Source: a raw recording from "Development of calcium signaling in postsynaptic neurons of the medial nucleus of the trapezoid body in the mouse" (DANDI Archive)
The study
The MNTB is a relay of glycinergic neurons in the auditory brainstem, each driven by a giant glutamatergic synapse, the calyx of Held. Calcium was imaged in brainstem slices from mice aged one day to three weeks, spanning hearing onset at about day 12, during receptor agonists or trains of electrical stimuli, to ask how calcium signalling changes with age.

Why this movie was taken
It is one of many recordings in the collection, here a postnatal day 15 mouse (sex not recorded) with electrical stimulation at 50 and 100 Hz. Stimulation times are not stored. Widefield GCaMP fluorescence brightens as calcium rises. Left: fluorescence at fixed contrast, not corrected for bleaching. Right: brief dF/F changes against each pixel's running 40 s median after removing a linear trend (black -2.0%, dark grey none, white +6.0%); slow or sustained changes are suppressed. Paired light and dark edges there suggest movement; horizontal bands or uniform shifts may be optical. Motion is uncorrected. 97 frames, about 2 s apart, 0 to 191.7 s; every second raw frame from 31 to 223 of 240, pixels binned 4x4. Scale not recorded. It was not chosen for its content and may be uneventful.

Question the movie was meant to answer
Does fluorescence in MNTB cells at this age change during the recording, and if so when, where and for how long?

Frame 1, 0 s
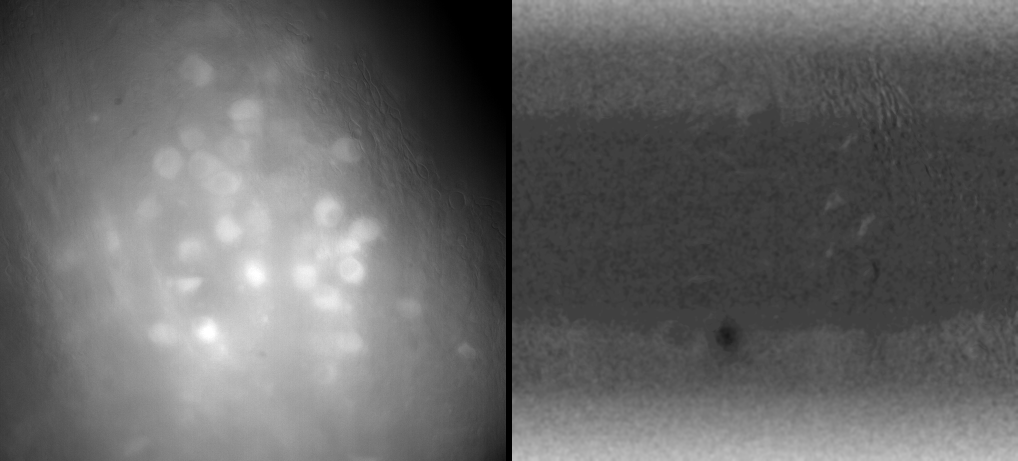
The MNTB's principal neurons appear here as a cluster of some two to three dozen round GCaMP-filled somata, with fibre-like strands, probably axon bundles, running along the flanks of the nucleus. Known from other work, each neuron receives one calyx of Held, whose glutamate opens AMPA and NMDA receptors and drives spikes one for one. Calcium then enters mostly through voltage-gated channels, with some through glutamate receptors, and buffers, pumps and exchangers clear it. After hearing onset NMDA receptors decline and calcium-buffering proteins increase (PMC7689866), and spikes are brief, so each should raise free calcium less at P15 than in a neonate. Trains at 50 and 100 Hz test whether entry still outpaces clearance.

At this moment, the nucleus shows no coordinated response. Resting fluorescence differs widely between cells, which could reflect sensor expression, depth or health as much as calcium, and a few somata have dimmer centres, consistent with GCaMP kept out of the nucleus. One bright neuron at the lower edge of the cluster sits below its own local median, so its calcium may be lower now than in the coming seconds. Faint light patches beside the somata nearest the dark corner (called lateral here, though the slice's orientation is not recorded) could be small calcium rises or slight movement; the broad horizontal bands are probably optical.

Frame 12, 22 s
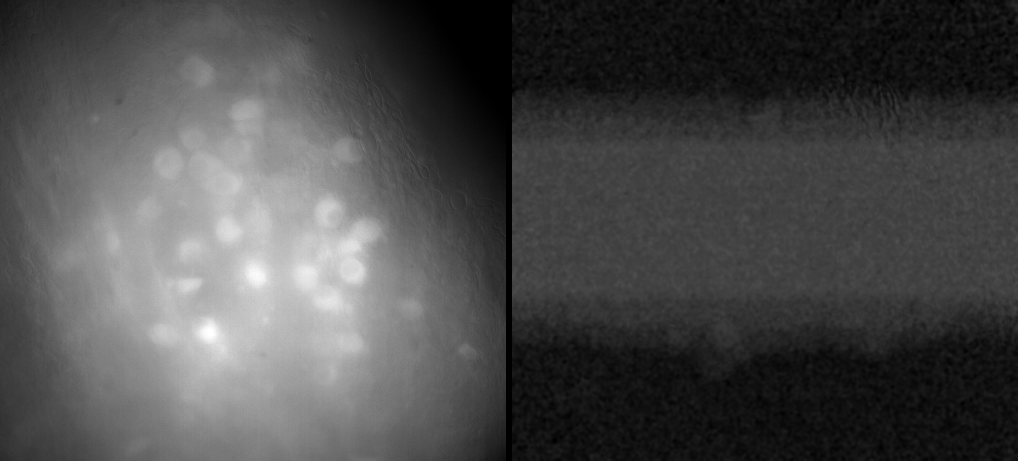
The MNTB neurons show no train-like calcium response over these 22 s: no soma brightens sharply and then decays, as expected if a train drove entry faster than pumps, exchangers and buffers could clear it. The bright neuron at the lower edge of the cluster climbs slowly instead, gaining almost 1% on the tissue at its level between 0 and about 20 s, most of it in the first 8 s. That could be a slow rise in its calcium or a small change in its depth relative to focus; one cell changing this gradually does not resemble a response to a train.

The largest change is at the two ends of the nucleus, which swing from sample to sample, up to 4–5% above their median at 14–16 s and 1–2% below it by 22 s. The swings stop at straight fronts and include the dark corner outside the tissue, so light level or camera readout is the likely cause, and small calcium changes there cannot be judged.

From 4 to 18 s, many somata and the lateral fibres carry paired light and dark edges together, so the slice is shifting slightly. This makes movement the likelier source of the earlier patches beside the lateral somata.

The quiet could mean that no train has yet been delivered, that the stimulated axons do not reach these cells, or that brief P15 spikes admit too little calcium to detect.

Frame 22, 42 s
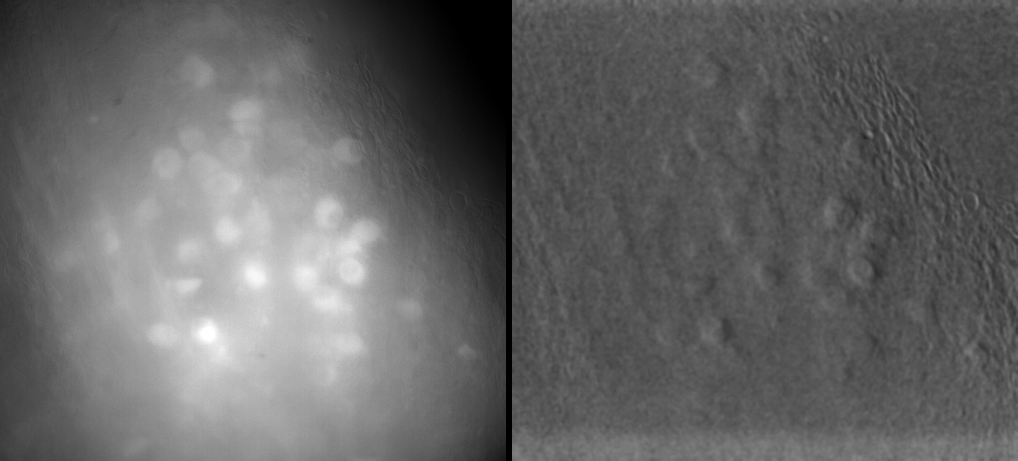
The MNTB neurons still show no calcium response of their own. No soma brightens and then decays over several samples, as GCaMP usually does after a train that loads a cell with calcium, and the resting differences between neurons persist.

The ends of the nucleus dim from 26 s and lie at or below −2% from 30 to 34 s, along straight fronts that cross somata, fibres and the dark corner, then rebound by 38 s. This is probably a change in light or camera readout, and it hides small calcium changes in the neurons beneath it.

The slice also moves. At 36 s many somata and the fibres flanking the nucleus carry dark and light edges on opposite sides. These nearly vanish at 38 s and return with reversed polarity by 42 s, so the tissue has probably swayed from one side of its median position to the other. Bath flow or slow relaxation of the slice could do this; nothing here ties it to a stimulus.

The middle of the nucleus rises gradually by about 1% from 34 to 42 s, by nearly the same fraction in the soma cluster and the flanking fibres. In P7 slices from this collection, a train brightens somata and neuropil together, but within one or two samples, so this slow climb is more likely optical. A small calcium rise shared by cells and neuropil could still be hidden beneath it.

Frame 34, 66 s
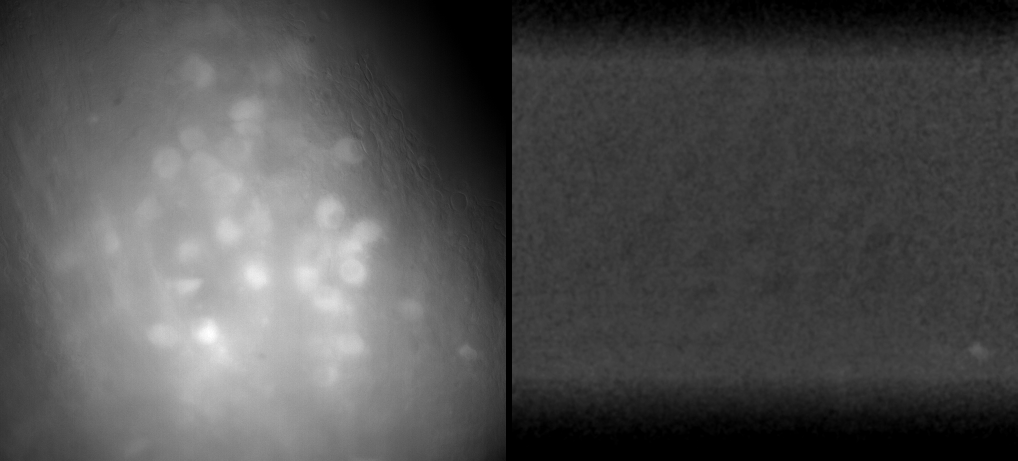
The MNTB principal neurons still show no calcium transient. The slice shifts once more at 46 s, with dark and light edges now mostly along the upper and lower sides of the somata, so the sway has changed axis. By 48 s the edges are gone, and the whole field, including the dark corner, stands about 1% above its median, fading by 52 s; that uniform rise is probably optical. From 50 to 62 s the tissue is nearly still and no soma brightens, which makes the quiet more convincing than before, although single-spike signals could still be missed.

At 64 s one small, isolated cell lateral to the main cluster, beyond the flanking fibres, begins to brighten, and by 66 s its centre stands a little under 1% above its surroundings. It has no dark partner edge, its neighbours do not change and the slice is almost still between 62 and 66 s, so a local calcium rise is likelier than movement. It could be an astrocyte, or a stray neuron; its small, angular outline only hints at glia. Nothing links it to stimulation. Several principal somata sit faintly below their median at 64 s with the rest of the tissue, perhaps through a drop in light. The dark bands across the tissue and beyond it are probably optical.

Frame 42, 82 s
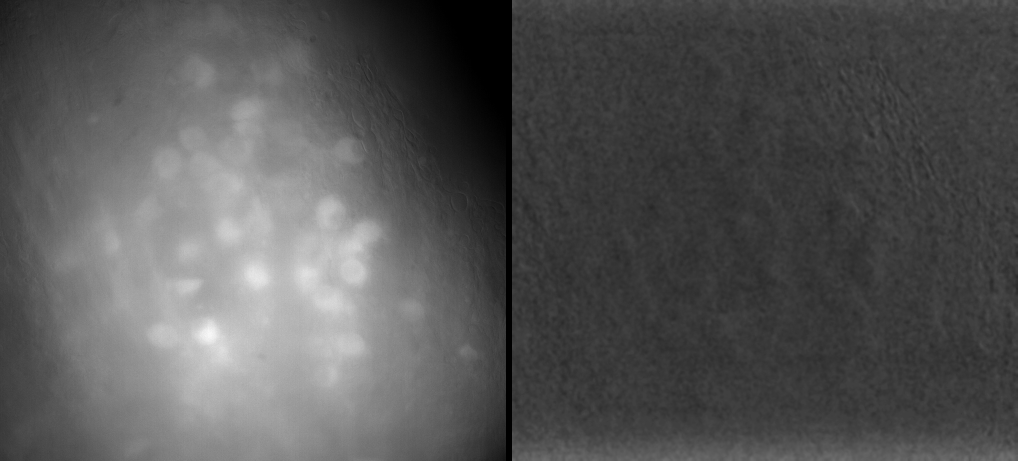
The MNTB principal neurons stay at their resting calcium level, with no soma brightening and decaying between 66 and 82 s. From 68 to 76 s the tissue is nearly still, so a sustained train response shared by many somata should have stood out. A brief transient between samples could still be missed.

The small lateral cell is nearly back at its baseline by 68 s, so its rise, seen at 64 and 66 s, lasted only a few seconds. Astrocyte somatic calcium rises elsewhere often last longer than 5 s (PMC5524333, awake mouse cortex), which weakens the astrocyte reading. A brief burst in a stray neuron would fit better; the slice shifts slightly between 66 and 68 s, but after the rise was already present, so movement does not explain its onset. The bright neuron at the lower edge of the cluster has a small dark spot at 68 s only, too brief to count as a calcium fall.

By 82 s the lateral fibres carry fine paired light and dark edges, faintly begun at 80 s, so the slice is probably shifting again rather than its axons loading calcium.

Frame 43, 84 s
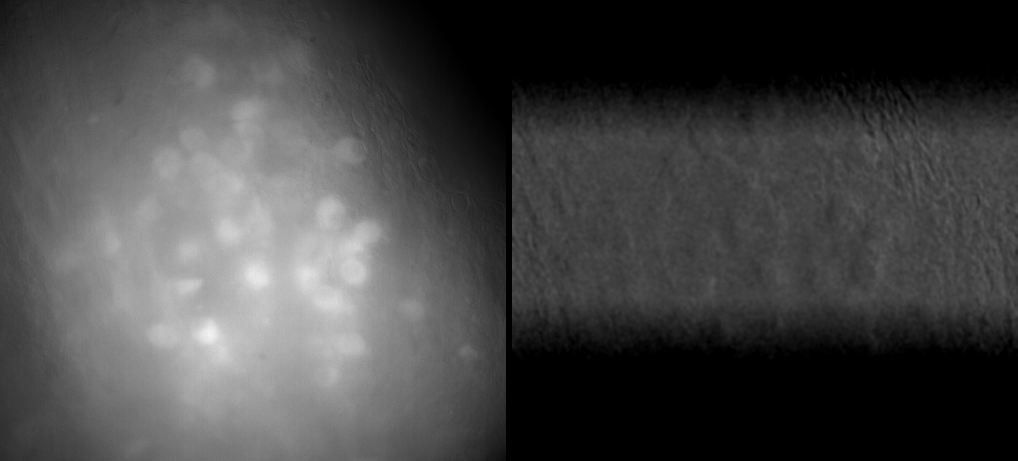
The MNTB principal neurons in the middle of the nucleus still show no calcium transient at 84 s: none brightens as a whole against its surroundings. The signal instead drops below −2% in straight-edged bands across both ends of the nucleus, cutting through somata, fibres and the dark corner outside the tissue alike. Calcium clearance would follow cell outlines, so a brief loss of excitation light or a camera-timing fault is far likelier. Whether it coincides with a stimulus is unknown, and the neurons beneath the bands cannot be judged in this sample.

Between the bands, the flanking fibres keep their paired light and dark edges, now stronger than at 82 s. The slice is therefore still shifting, which supports the earlier reading. A faint light sliver beside the half-moon-shaped soma, and weak streaks among the lateral somata, probably reflect the same movement rather than calcium entry.

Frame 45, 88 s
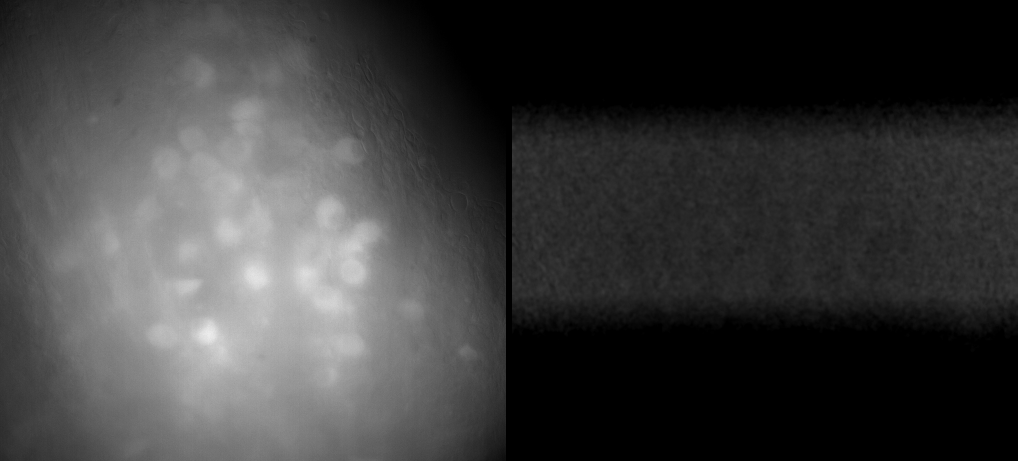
The MNTB principal neurons visible between the dark bands show no calcium transient from 84 to 88 s. The slice settles: the paired edges along the flanking fibres weaken at 86 s and are almost gone by 88 s. With movement fading, a soma-shaped rise of a few per cent should have been easier to see in the middle of the nucleus, yet none appears.

The dimming persists and spreads. The unclipped strip narrows, and by 88 s its signal has fallen to about 0.7% below the local median, with no soma or fibre standing out. Calcium clearance or weaker synaptic drive should differ between cells and neuropil, so this uniform fall is probably optical, perhaps a drift in illumination or its timing against camera readout. The end bands have now lasted three samples, as a similar dimming did at 30 to 34 s, so the fault can outlast a single frame. Neurons under the bands keep their resting brightness pattern, but small calcium changes there remain hidden.

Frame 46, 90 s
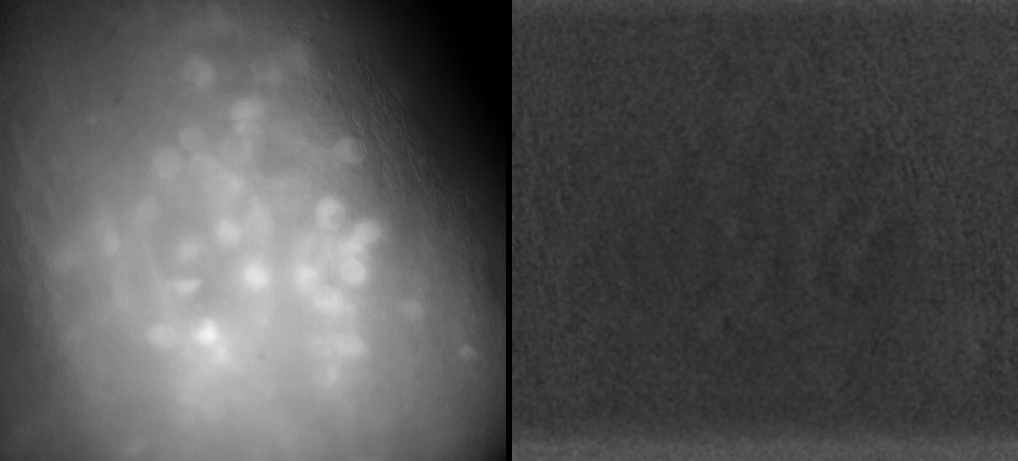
The MNTB principal neurons emerge from the dimming with no calcium transient. The bands vanish within one sample, so somata at both ends of the nucleus can be judged again, and none stands above its surroundings. In P7 slices from the same collection, the rise after a train takes roughly 6 to 14 s to fade, so a response of that kind during the hidden samples should still be visible now; a small or quickly cleared rise could have been missed.

Fluorescence returns together in somata, fibres and the dark corner outside the tissue, supporting an optical cause for the 84 to 88 s dimming. The centre of the nucleus stays a few tenths of a per cent below its median, slightly lower than its margins, but this is too diffuse to assign to calcium clearance.

Fine paired edges faintly reappear along the lateral fibres, so the slice has probably shifted slightly again. The weak mottling among the lateral somata fits that movement too.

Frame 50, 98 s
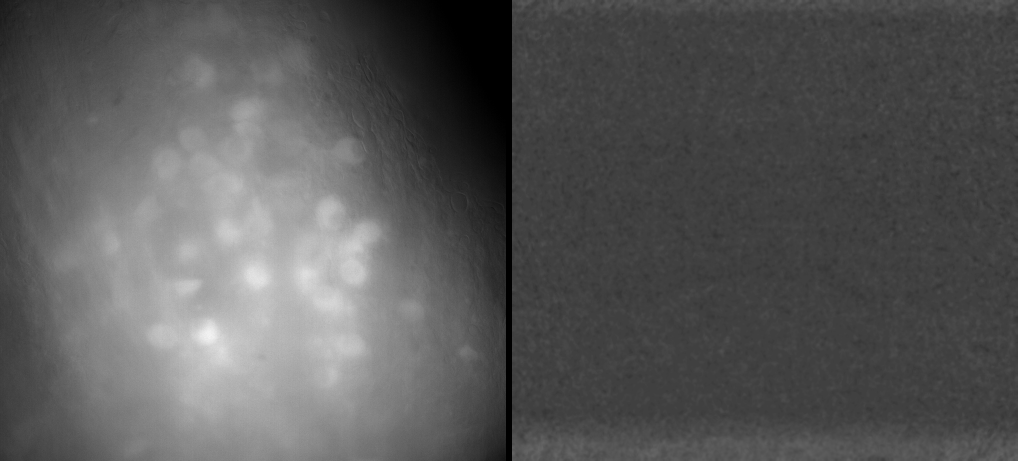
The MNTB principal neurons stay at their resting calcium level through 98 s, with no soma rising and then decaying over successive samples. The silence from 92 s is informative. In two P7 recordings from this collection with the same clip timing, fluorescence jumps by about 4 to 7% at 92 s across somata and neuropil, then fades over about 6 to 14 s. Here the middle of the nucleus changes by no more than a few tenths of a per cent and no soma gains on its surroundings. If this recording followed the same timetable, which is not confirmed, the P15 response was far smaller or the stimulus did not reach these cells.

The diffuse deficit across the centre of the nucleus at 90 s fades by 94 s without leaving cell outlines. It therefore looks like the tail of the optical dimming rather than calcium clearance. The slice also settles: the lateral fibres lose their paired edges after 92 s, and only faint slivers remain at 94 s beside the half-moon-shaped soma and the lateral cluster. By 98 s somata, fibres and neuropil all sit close to their local medians, one of the clearest views so far of a quiet nucleus.

Straight-edged dimming returns at both ends of the nucleus at 96 s and is gone at 98 s. Its recurrence favours an intermittent mismatch between illumination and camera readout.

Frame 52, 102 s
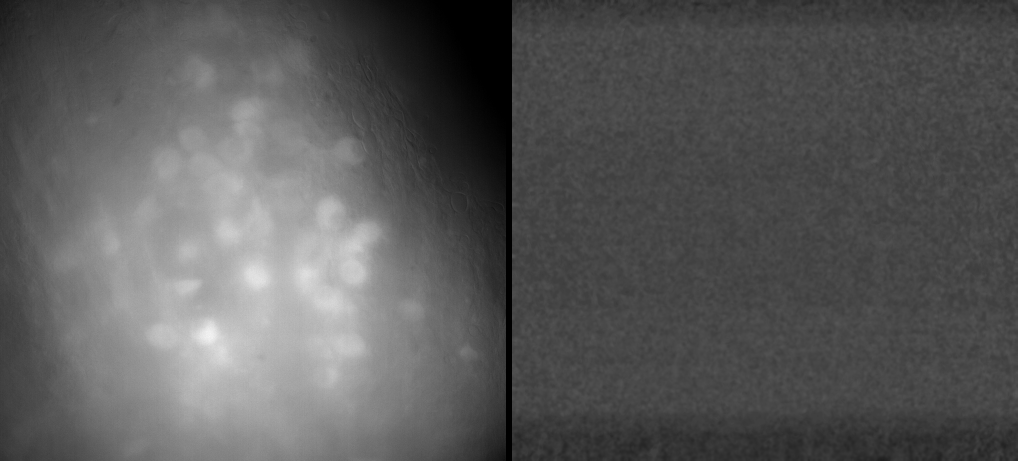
The MNTB principal neurons remain at rest from 98 to 102 s. Somata in the middle of the nucleus stay visible in every sample, and none rises above its neighbours. The nucleus and flanking fibres also lack clear paired edges, so the slice is nearly still and movement is unlikely to be masking a sizeable response in these cells.

At 100 s, straight-edged dimming again hides calcium changes in neurons toward both ends of the nucleus. By 102 s those cells are readable, apart from thin margins, with no afterglow of the kind a strong train might leave. The dimming at 96 and 100 s, with clear samples between, adds to the case for a camera or illumination timing fault.

Most of the field, including the dark corner outside the tissue, sits 0.1 to 0.2% above its median at 102 s. A train response can involve neuropil as well as somata, so uniformity alone does not exclude calcium, but a change this small that extends outside the tissue is probably optical.

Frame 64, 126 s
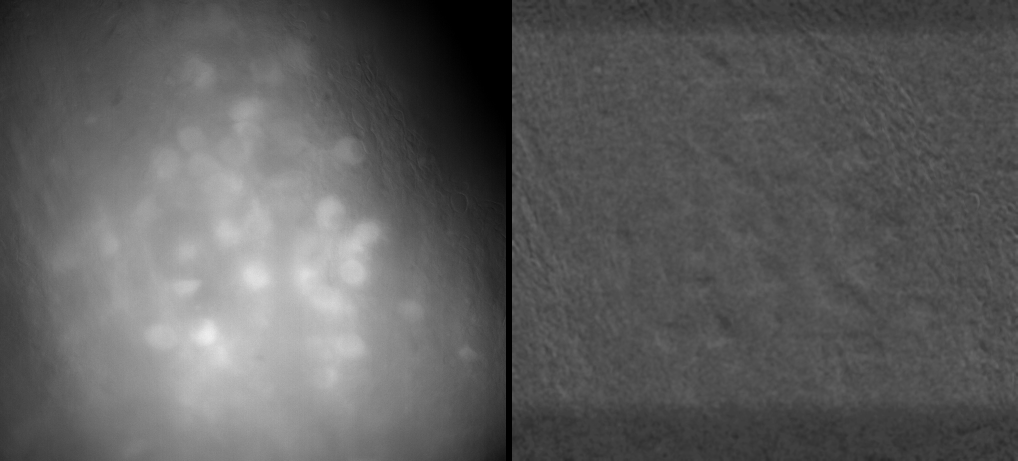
The MNTB principal neurons still show no calcium transient from 102 to 126 s: no soma brightens as a whole and then fades. Most somata slowly lose contrast with the neuropil instead. The bright neuron at the lower edge of the cluster goes from about 9% to 8% above its surroundings over this interval, continuing a fade that began in the first minute, while a few other cells hold steady or gain slightly. Slow focus drift is likelier than calcium falling in most cells at once, though bleaching or calcium could add to it.

The slice also moves. Faint edges appear around somata and lateral fibres at 110 s, small dark and light marks persist near the half-moon-shaped soma at 114 and 118 s, and by 126 s paired edges run along both flanks of the nucleus. The bright lower neuron then has a dark upper side and a light lower side, so it has been displaced rather than lost calcium. Such slow drift could hide a rise of about 1%, but probably not a strong response to a train.

The middle of the nucleus climbs gradually to about 0.6% above its median by 124 s, equally in cells, fibres and the dark corner. The ends brighten at 106 and 122 s and dim at 126 s. These shared, slow or straight-edged changes are probably optical.

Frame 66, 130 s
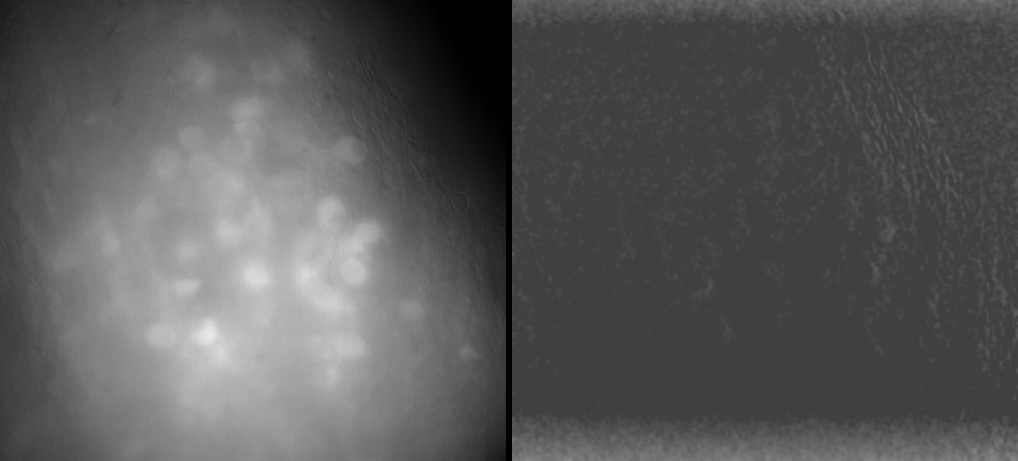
The MNTB principal neurons show no calcium transient from 126 to 130 s, with no soma brightening as a whole and their brightness relative to one another almost unchanged. By 130 s much of the nucleus sits at almost exactly its local median, with unusually little pixel noise. That flatness probably means the running median is almost the measured value itself, so small calcium changes could vanish there and it cannot show that entry and clearance balance. Raw fluorescence gives no sign of a rise either; it falls by just under 1% in the cluster over these samples, and by similar or smaller amounts in the tissue around it.

Small light slivers beside the half-moon-shaped soma, the bright lower neuron and the outer side of the lateral cluster follow cell edges rather than filling cells. The bright neuron's upper side was dark at 126 s and is now faintly light, and the lateral fibres carry stronger streaks, so the slice has probably shifted again. The ends brighten across tissue and background alike, which is optical.

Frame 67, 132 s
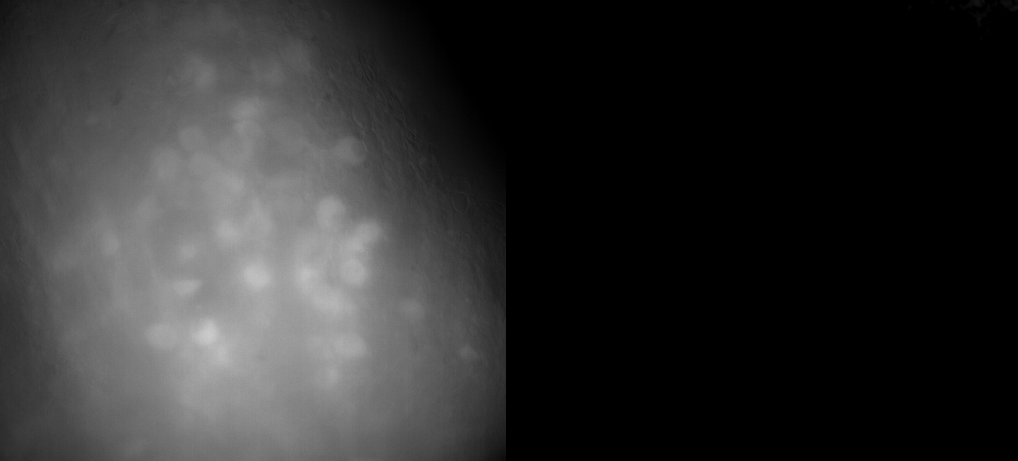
The MNTB principal neurons all lose fluorescence together at 132 s, almost certainly because less excitation light reaches them, not because they clear calcium. Raw fluorescence drops plainly within one 2 s sample in somata, neuropil and flanking fibres, and dF/F falls to or below −2% almost everywhere. A fall in calcium should follow cell outlines and vary with each neuron's resting calcium and extrusion rate. Here the bright neuron at the lower edge of the cluster, the half-moon-shaped soma and the lateral cluster keep their relative brightness. Only the far corner outside the tissue is partly spared, probably because camera offset makes up more of its signal.

The fibres and soma outlines stay in place and similarly sharp, so a large shift or loss of focus is unlikely. No soma stands out in raw fluorescence, arguing against a strong selective response, but a change of a few per cent would be hidden. A lamp or shutter fault is probable; a link to stimulation is unknown.

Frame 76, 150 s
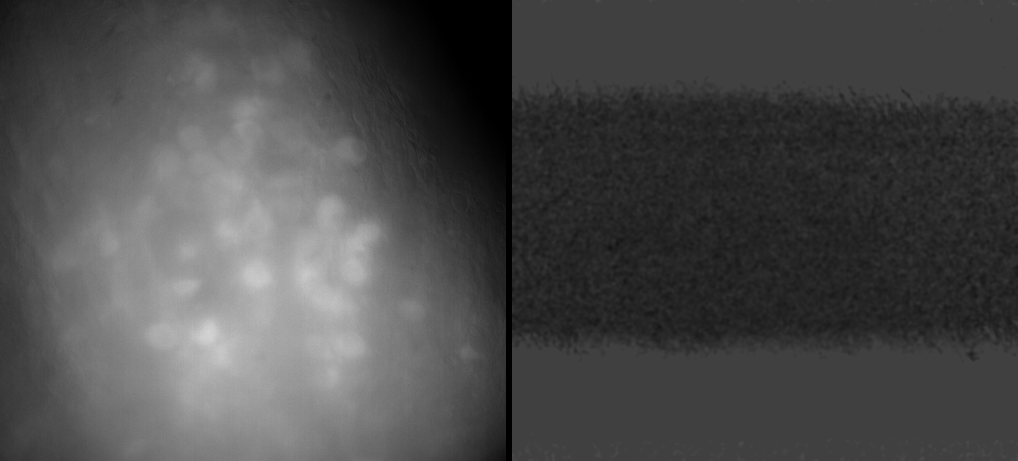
The MNTB principal neurons come slowly out of the dimming with no sign of having loaded calcium, so the episode still looks like lost excitation light. Somata, neuropil and fibres all stay about 6% below their raw level at 130 s until 136 s, then regain light gradually. The soma cluster is still 4.6% low at 144 s and 3.5% low at 150 s, and the cells keep their relative brightness. A shared calcium fall and rebound should vary between neurons, yet no soma outline appears during recovery.

The ends of the nucleus reach their local median first, by 150 s, while the middle lags just under 1% below. This does not mean that the light has returned there, because the running median has itself been pulled down by the dim samples. The division cuts straight across cells and the dark corner outside the tissue, so it reflects illumination, readout or that median rather than calcium.

A strong train between 132 and 140 s might have left a decaying glow at 144 s, and none is seen; a small or quickly cleared response could have been missed. The small lateral cell that brightened at 64 to 66 s has a tiny dark mark beside it from 144 to 150 s, more likely slight displacement than calcium clearance.

